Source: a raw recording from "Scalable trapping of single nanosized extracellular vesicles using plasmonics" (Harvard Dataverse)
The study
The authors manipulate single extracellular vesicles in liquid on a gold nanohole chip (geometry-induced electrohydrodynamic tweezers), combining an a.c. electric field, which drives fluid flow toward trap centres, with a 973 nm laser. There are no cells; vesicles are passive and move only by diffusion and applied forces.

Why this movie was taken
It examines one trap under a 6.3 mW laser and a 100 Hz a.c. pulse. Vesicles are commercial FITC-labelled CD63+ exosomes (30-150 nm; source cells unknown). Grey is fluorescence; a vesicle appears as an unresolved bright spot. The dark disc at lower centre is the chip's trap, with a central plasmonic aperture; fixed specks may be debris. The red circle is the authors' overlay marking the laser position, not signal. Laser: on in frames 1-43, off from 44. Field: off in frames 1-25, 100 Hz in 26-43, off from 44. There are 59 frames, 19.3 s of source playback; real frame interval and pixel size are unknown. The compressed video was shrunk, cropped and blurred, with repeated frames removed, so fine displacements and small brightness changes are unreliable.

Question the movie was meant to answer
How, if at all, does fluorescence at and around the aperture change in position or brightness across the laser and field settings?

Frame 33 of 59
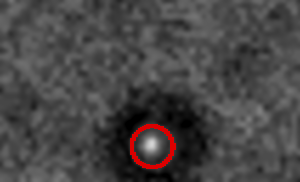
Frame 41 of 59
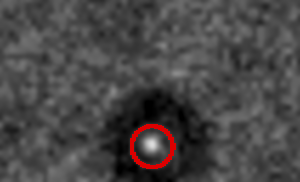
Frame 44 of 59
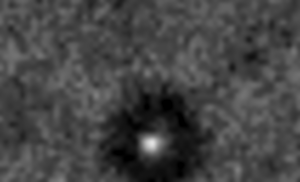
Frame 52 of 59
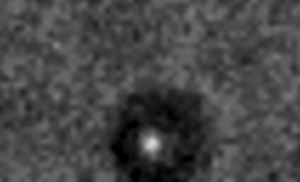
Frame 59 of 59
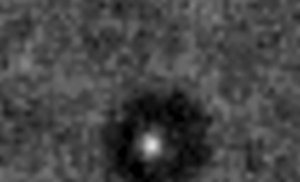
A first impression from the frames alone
The vesicle stays without power, and its signal keeps the form acquired during the pulse. Seen: from frame 44 to 59 the spot stays at the aperture, compact and in its post-onset position, with no departing spot. Established: optical attraction ends when the laser stops and a free vesicle of this size diffuses away; per the notes, unheld vesicles in a companion recording left within nine frames. Inference: the vesicle is now attached to the gold, and because the signal does not relax to its broad pre-pulse form, the pulse may have caused the attachment. The low-frequency pulse would then act as a switch from reversible trapping to immobilisation. Causation is unproven because this vesicle had no laser-off test before the pulse.

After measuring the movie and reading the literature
Pulsed vesicle stays put after power off
In the one vesicle filmed, a low-frequency electric pulse was followed by the vesicle staying in place after both laser and field were switched off, which is the fixing step that the authors say this movie shows.

The decisive comparison is missing: no movie I opened shows a laser-held vesicle switched fully off without a pulse. What follows therefore confirms staying, not its cause.

What is seen. The movie has one vesicle and one switch-off. With laser alone its spot is broad, dim and scattered. In the first pulse frame it steps about 3 px, narrows (sigma 8.2 to 6.8 px) and brightens (core 156 to 207), with no trend in the 25 frames before. When laser and field go off, it stays for 16 of 16 frames. Position, width and brightness do not differ measurably from the pulse phase, and contrast stays at 0.93-1.07 of its pulse value. The chip background moves by 0.05 px or less and frames are not repeated.

Would a free vesicle have left? In movie 4, after the 3.5 kHz field stops, 7 of 7 unlit vesicles fall below half contrast within four frames, and none is visible by frame 50; the one under the laser stays. My first version said eight; that was a miscount. The comparison assumes similar frame timing, and those seven were held by the field, not by light.

What is inferred. Since switching the laser off changes nothing, attachment to the surface is the best explanation. That the pulse caused it rests on timing and on the authors' account. A vesicle loosely tethered beforehand and then pressed flat would look the same.

Measurements that do not help. Integrated signal rises 13% at onset, so the change is not simply sharpening. Vertical scatter is slightly, not significantly, larger after switch-off than during the pulse. One loss measure failed for the dimmest vesicle in movie 4. When that chip is moved, the laser-held vesicle travels with its trap out of the laser, but the field is on, so this says nothing about sticking.

Could processing produce it? Blur, compression and removal of repeated frames make small shifts and brightness steps doubtful, and clipping before the blur is possible. They cannot easily make a spot persist for 16 changing frames. The excerpt's short end does limit the word 'permanent'.

Source. The paper reports this directly: low-frequency immobilisation, citing this movie, with pressing to the surface, van der Waals holding and 'zero-power trapping'. The nearest separate case opened is nanotube deposition (PMC6444741). Left as new is one spot's measured step. The observation is true, the interpretation is the authors' own, and this is not a new finding.

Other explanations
1. Vesicle already attached before the pulse, loosely tethered and then pressed flat: about 10%. For: it stayed at the aperture for 25 frames, and no pre-pulse switch-off excludes this. Against firm attachment: before the pulse it is wider and more scattered (y 0.8 against 0.3 px; variance test p 0.01) and then steps about 3 px.
2. Laser dwell, not the pulse, caused sticking: about 6%. For: no matched control. Against: no trend during frames 1-25 in any measure (p at least 0.38); the change appears in frame 26.
3. Slow escape beyond the window: about 3%. For: only 16 frames and unknown timing. Against: flat contrast and faster loss in movie 4.
4. Aperture glow or video artefact: about 1%. Against: 17 of 17 empty traps in movie 4 have contrast only 3-12 in frames 30-40; they drift up to 28 later, against 153 for the held vesicle. The main movie's background keeps changing between frames.

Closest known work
PMC10412615 (opened): nearest, and the source itself. Same movie, effect, switch and proposed mechanism. Left as new: only the per-frame measurement of one spot.
PMC6444741 (opened): carbon nanotubes trapped reversibly by laser and a.c. field, then fixed so that they stay after both are off. Differs: nanotubes, indium tin oxide, a stronger field with d.c. offset.
PMC13002945 (opened in passages): related vesicle trapping at 1-10 kHz, designed to avoid surface immobilisation; no low-frequency fixing in the passages read.
PMC7235070 (abstract opening only): a.c. electrokinetic immobilisation of dye molecules.

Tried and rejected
Correction to my first version: it counted 8 of 8 unlit vesicles leaving in movie 4. The recount finds 8 occupied traps, of which 1 is under the laser, so the count is 7 of 7.
The 25%-of-base measure failed for the dimmest of the seven (trap 17, base 51): it flickers above the limit until frame 75 because late background (about 11) is 22% of its base. By eye that trap looks like its empty neighbours by frame 48.
Drift, illumination change and repeated frames were rejected.
No-pulse controls sought: in movie 4 the laser-held vesicle travels with its trap when the chip moves out of the laser (chip shift 104 px; spot x 308 to 203), but the 3.5 kHz field is on, so this cannot separate holding from sticking. In movie 5 the spot stays at field-off (frames 66-80), but the laser is still on. Movie 3 has no recorded switching.

